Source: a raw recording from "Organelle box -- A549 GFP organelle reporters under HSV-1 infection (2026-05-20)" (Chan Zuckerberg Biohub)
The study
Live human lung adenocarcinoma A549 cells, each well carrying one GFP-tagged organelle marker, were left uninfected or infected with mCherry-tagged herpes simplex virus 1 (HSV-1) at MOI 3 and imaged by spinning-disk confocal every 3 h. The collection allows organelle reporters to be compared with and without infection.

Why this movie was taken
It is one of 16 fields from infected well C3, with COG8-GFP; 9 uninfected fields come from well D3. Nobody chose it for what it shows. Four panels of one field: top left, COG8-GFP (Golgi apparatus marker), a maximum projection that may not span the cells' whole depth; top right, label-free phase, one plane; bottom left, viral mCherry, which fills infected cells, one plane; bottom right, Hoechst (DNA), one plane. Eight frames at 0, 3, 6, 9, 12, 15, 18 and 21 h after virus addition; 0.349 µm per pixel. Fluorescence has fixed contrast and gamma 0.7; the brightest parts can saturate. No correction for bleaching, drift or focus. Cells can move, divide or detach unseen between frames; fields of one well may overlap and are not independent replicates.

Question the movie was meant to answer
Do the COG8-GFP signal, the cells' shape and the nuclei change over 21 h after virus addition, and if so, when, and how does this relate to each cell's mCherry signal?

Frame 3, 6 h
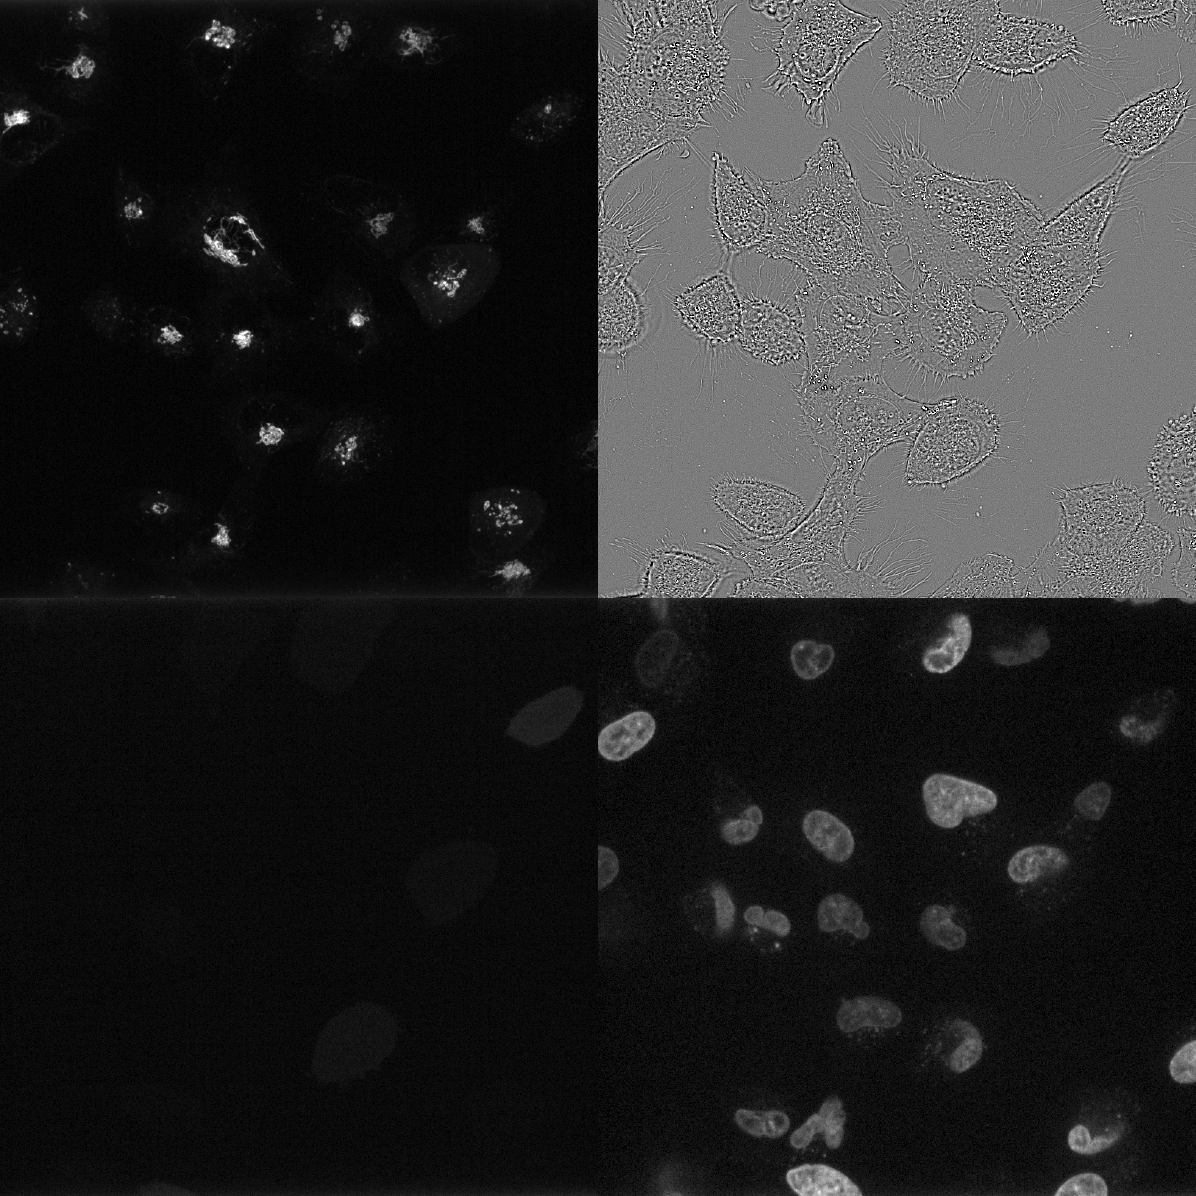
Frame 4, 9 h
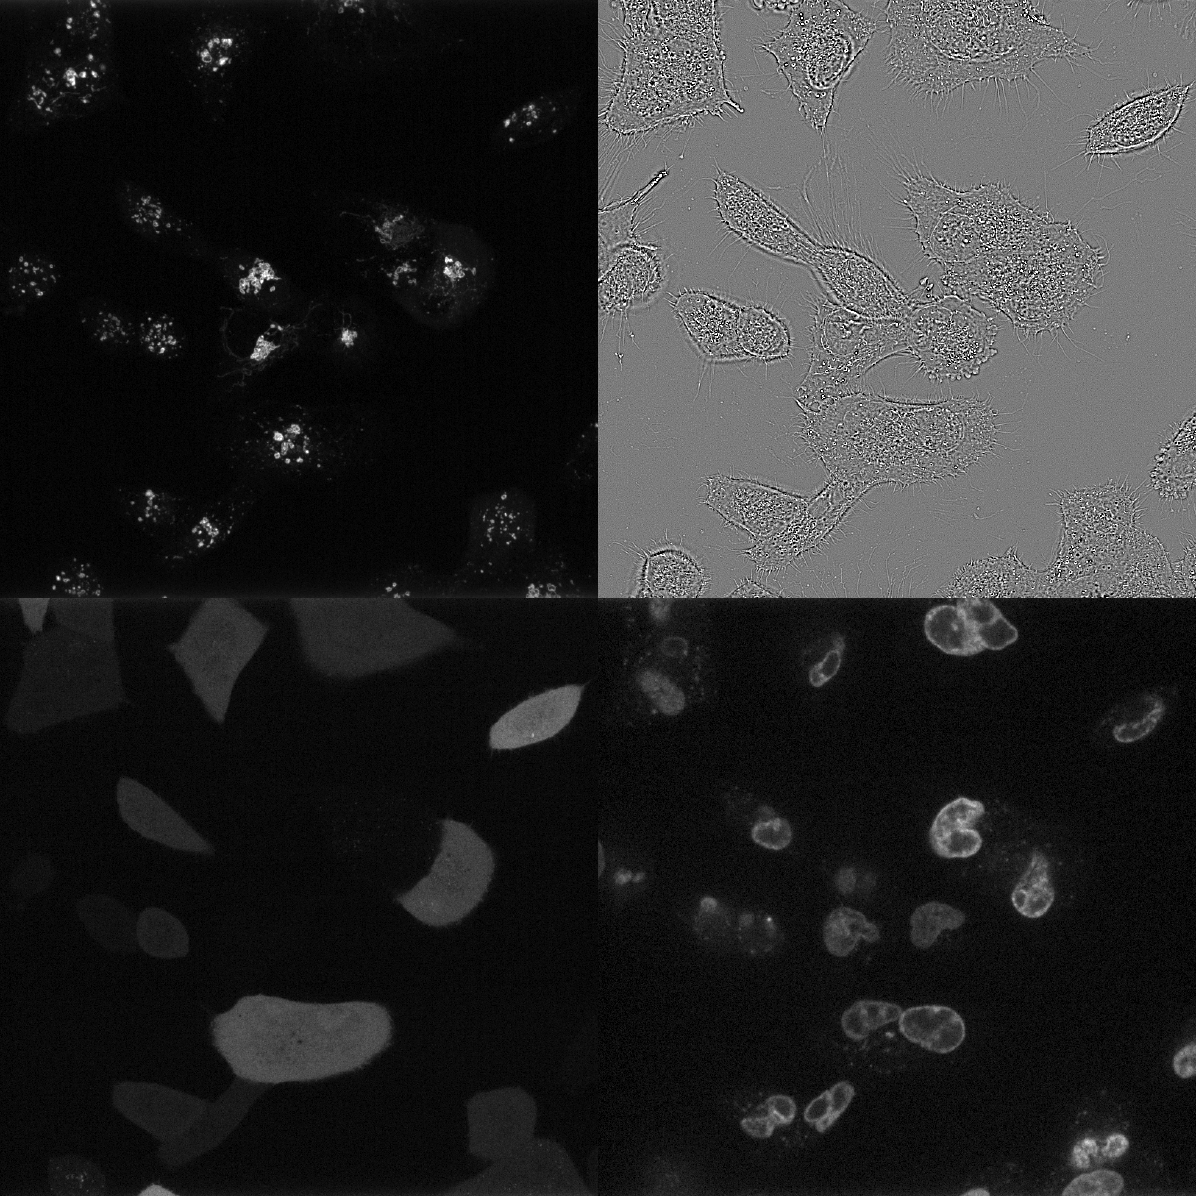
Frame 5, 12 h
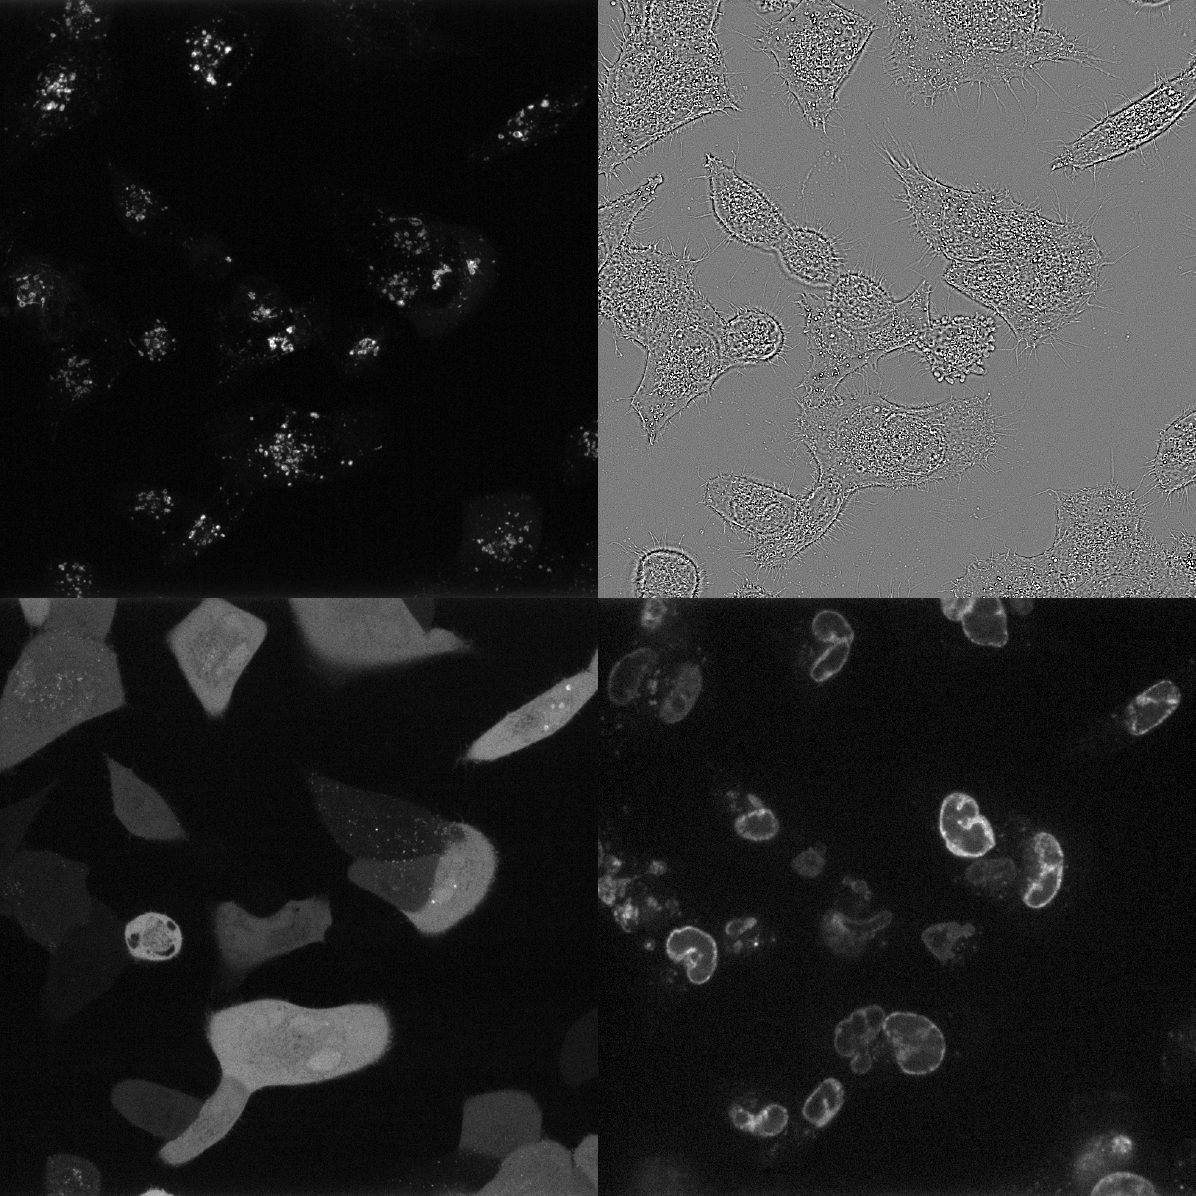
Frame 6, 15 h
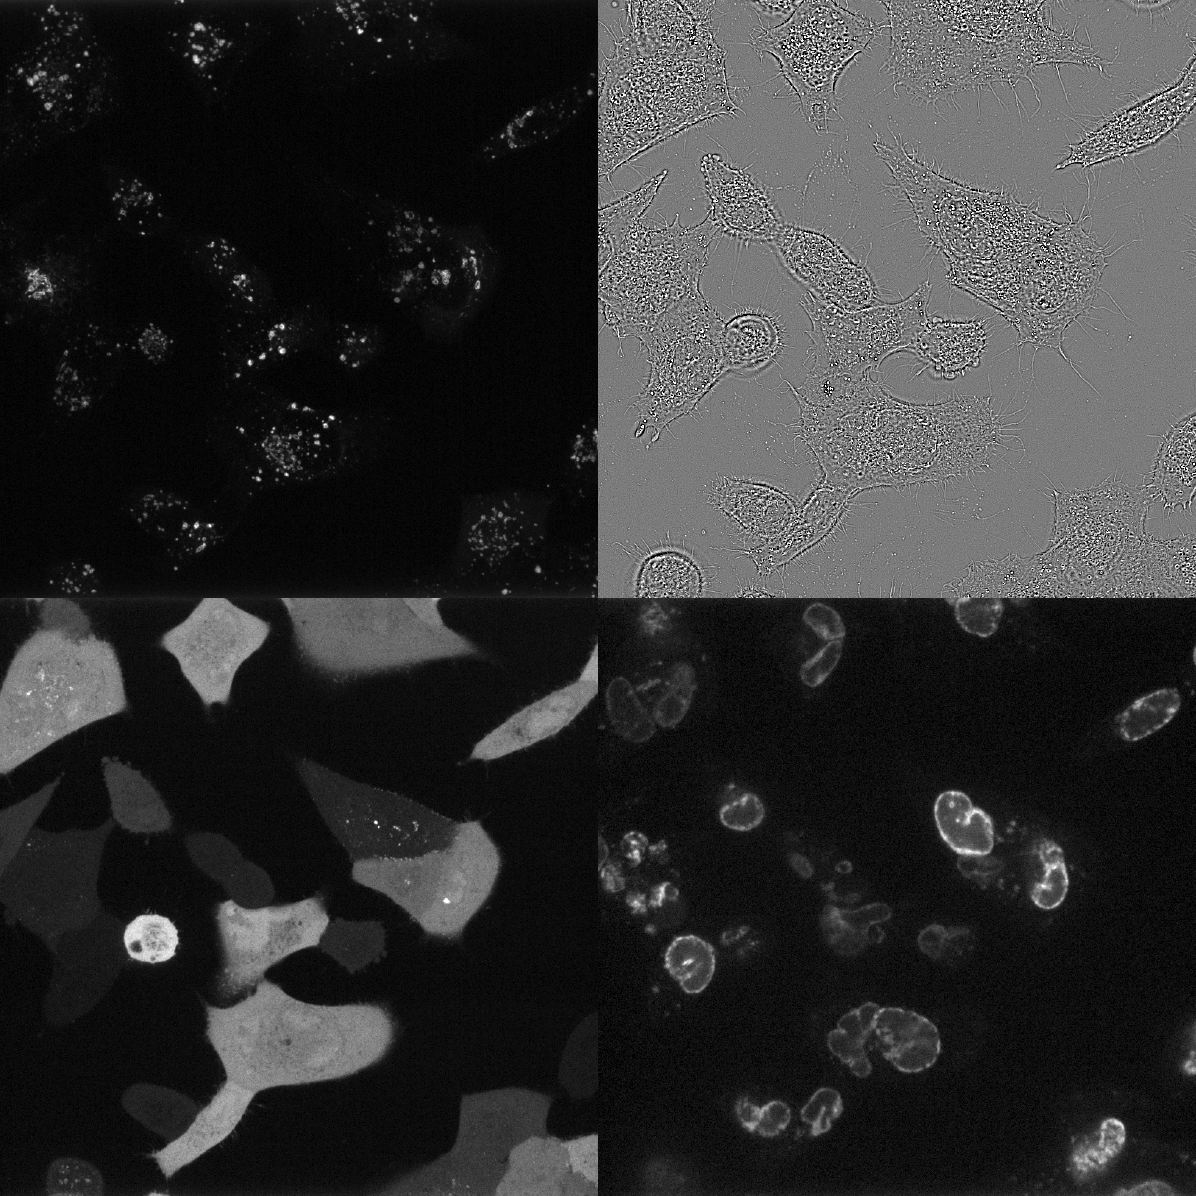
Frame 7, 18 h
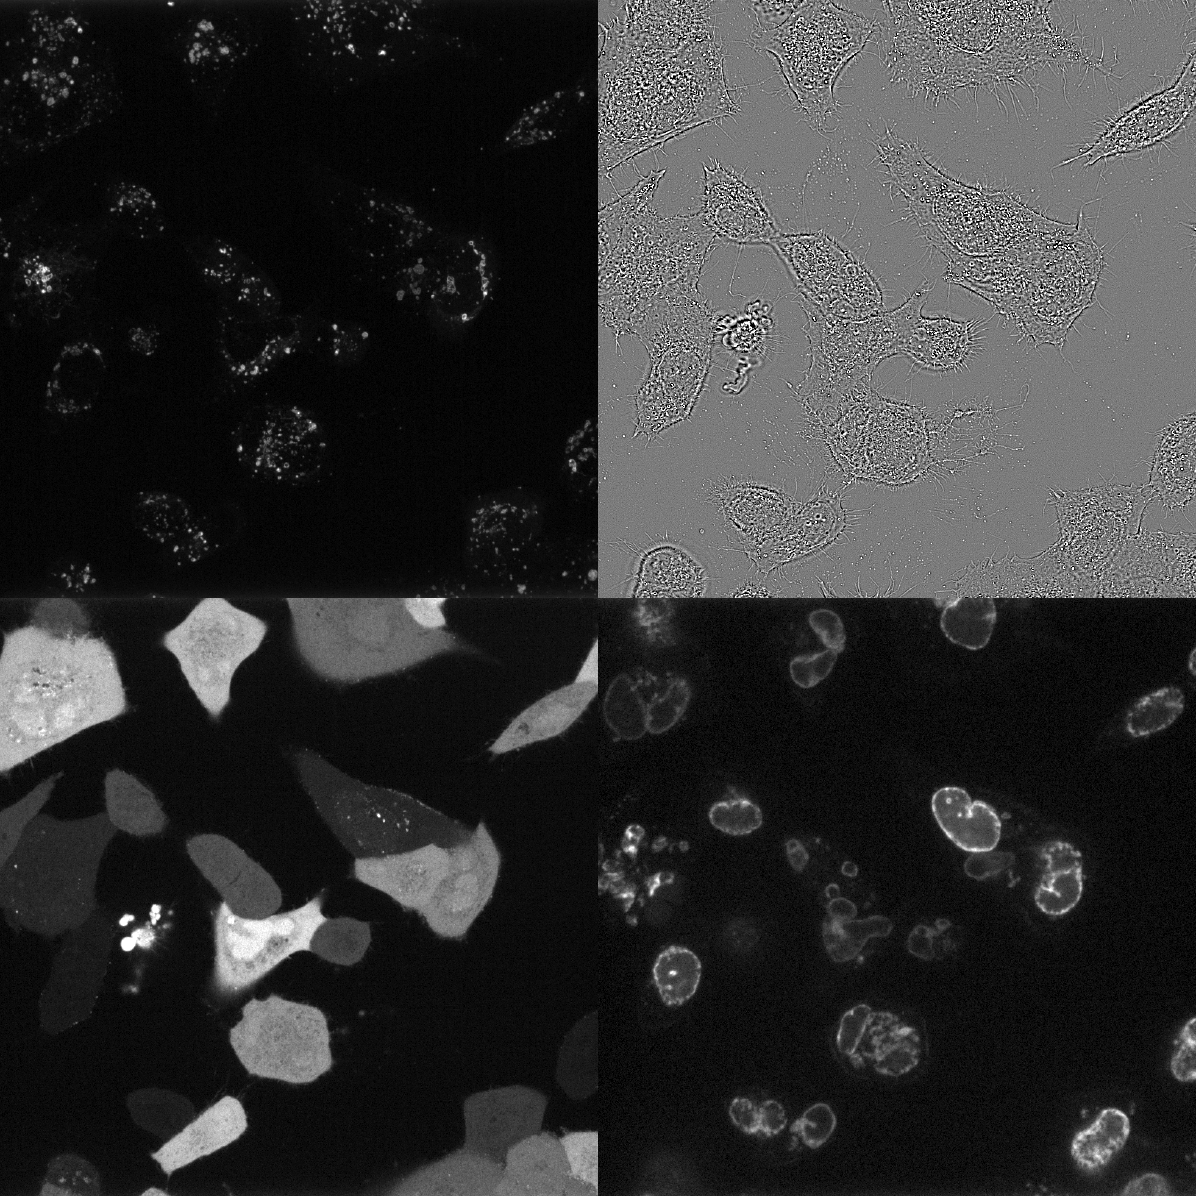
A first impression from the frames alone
One cell's reversible Golgi dispersal may be a failed mitosis, not recovery from viral Golgi damage. Frames: the cell is round with scattered COG8-GFP at 6-9 h. By 12 h it is flat with DNA in many separate clumps, and by 15 h its Golgi has regathered, staying clustered to 21 h. The clumps persist for 9 h without visible death. Established: mitotic cells round up and disperse their Golgi, and slippage without segregation gives a flat multi-micronucleated cell whose Golgi reassembles; ICP0 can disrupt centromeres and mitosis. Inference: one aborted mitosis would explain rounding, clumping and Golgi recovery together. The notes treat the regathering as reversal of viral dispersal at low expression. It would also show that an infected cell can still rebuild a clustered Golgi. No condensed mitotic figure was caught.

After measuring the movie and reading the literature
One infected cell regathers its Golgi amid micronuclei
One of 26 herpes-infected cells followed pulled its scattered Golgi back into a lasting cluster, and its DNA lay in many small pieces; a failed cell division could explain the DNA but was not seen, and its earlier rounding and Golgi scatter looked like those of infected neighbours showing no sign of dividing.

Untested first: no frame shows mitosis in this cell. With 3 h spacing and one DNA plane, condensation, spindle, nuclear envelope and caspase cannot be tested, so the cause below is inference.

Seen: one infected cell at the left edge is round with COG8-labelled Golgi in separate spots at 6-9 h, and from 12 h is flat with many DNA clumps around one Golgi cluster lasting to 21 h. Golgi radius falls from 5.4 um at 9 h to 3.6 um at 15 h and is 4.1 um at 21 h; bright COG8 rises 4.4-fold. Of 26 infected tracks in four fields of one well, it alone met a sustained-regathering rule, at three thresholds, and it alone did not lose COG8. A few others narrowed briefly or only at 21 h while fading, and many were compact at 9 h and could not qualify. Windows were placed by hand.

One failed mitosis for everything is weakly supported. Rounding was field-wide in infected wells (textured area 0.86 to 0.53 here; no fall in two controls). The scatter at 9 h matches retracted neighbours (punctate fraction 0.58 against 0.46-0.58) and not two control metaphases, where bright COG8 nearly vanishes (1-5k against 67k). Other control mitotic figures are spotty (0.35-0.63), so mitosis is not excluded.

The nuclei favour abnormal mitosis, about even odds. In C_3_11 a cell passes from compact Golgi (537k) to a round stage with almost none (4k), then to compact clusters beside several small nuclei. But all three comparison cells with fragmented nuclei later dispersed their Golgi. Interphase lobulation, common here, fusion at the frame edge and apoptosis remain open. Low viral expression alone is unlikely: neighbour C has less mCherry and its Golgi spread.

Could the processing have produced it? The GFP is a maximum projection that may miss the top of a tall round cell, so part of the 4.4-fold rise, and some apparent scatter at 9 h, may be geometry. Gamma and saturation (grey 255 at 18-21 h) make intensities approximate. The DNA clumps are one optical slice: a single lobed nucleus cut through could look like several bodies, though the clumps persist over four frames. Geometry would also affect other rounded neighbours, none of which gathered lastingly.

Known: ICP0-driven centromere loss with stalled mitosis (PMC3447814), and HSV-1 Golgi compaction then fragmentation (PMC7948757). New, if real, is only the lasting Golgi cluster in one such cell. The record has no paper. Observation confirmed; interpretation partly supported.

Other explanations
1) Interphase nuclear lobulation or fragmentation during retraction, no mitosis (about 27%). For: many infected nuclei become lobed at 6-12 h; some were lobed at 0 h. Against: by eye no other nucleus in this field broke into so many pieces.
2) Fusion with, or arrival of, an unseen cell at the left edge (about 13%). For: COG8 sum rises x4.4; multinucleate cells occur. Against: smooth mCherry rise; Hoechst within the range of single nuclei; cell in frame at 9 h. Untested: its outline could not be segmented from 12 h.
3) Apoptotic fragmentation (about 10%). Against: spreads for 9 h without blebbing; a dying neighbour blebs and collapses. No caspase readout.
4) Early-stage viral Golgi compaction (PMC7948757) or low viral expression, compatible with any nuclear cause. For: low mCherry. Against: neighbour C has lower mCherry yet its Golgi spreads.
5) Projection geometry: see full report; may contribute to the brightness rise.

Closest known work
Nearest opened: PMC3447814 (passages). States that ICP0 destabilises centromeres so cells expressing it before mitosis stall early, then divide prematurely without segregation, giving aneuploidy. Same: proposed mechanism. Differs: passages read have no Golgi and no live follow-up. Left as new: only the lasting Golgi cluster in one such-looking infected cell.
PMC7948757 (opened, passages): HSV-1 Golgi compacts from stage 1 to 3, then fragments at stage 4. Differs: opposite order to this cell.
PMC2882321 (opened, passages): ICP0 dismantles microtubules and may stall mitosis. Differs: no Golgi regathering in passages read.
PMC5676043 (opened, passages): live HSV-1 imaging; 14% of infected cells divided after viral expression began; 70% of dividing cells showed no additional expression after mitosis. Differs: no Golgi or micronuclei in passages read; here mCherry kept rising.
PMC5572415 (opened, passages): HSV-1 Golgi fragmentation in neurons; cites Vero and HEp-2 cells.
PMC112980: not in the open collection, not read. PMC6274067, PMC8834581: abstracts only.

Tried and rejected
Phase-occupancy threshold saturated, replaced. First Golgi windows took in neighbours at 18-21 h (Rg 5.2, 7.0) and were replaced by re-centred circles, then by fixed windows; in a check neighbour C's 9 h window had drifted onto another cell (8.4 um, versus 4.4 with the fixed window). mCherry-outline segmentation of the target leaked into neighbours from 12 h (bbox to x 185), so its cell-relative spread is not reported. Bright-blob count rejected as mitotic index. mCherry area fraction rejected, threshold near background. Estimated drift at most about 11 px per interval. Absence of a condensed figure is uninformative: the mitosis-like round cell in C_3_11 also shows almost no in-plane DNA.

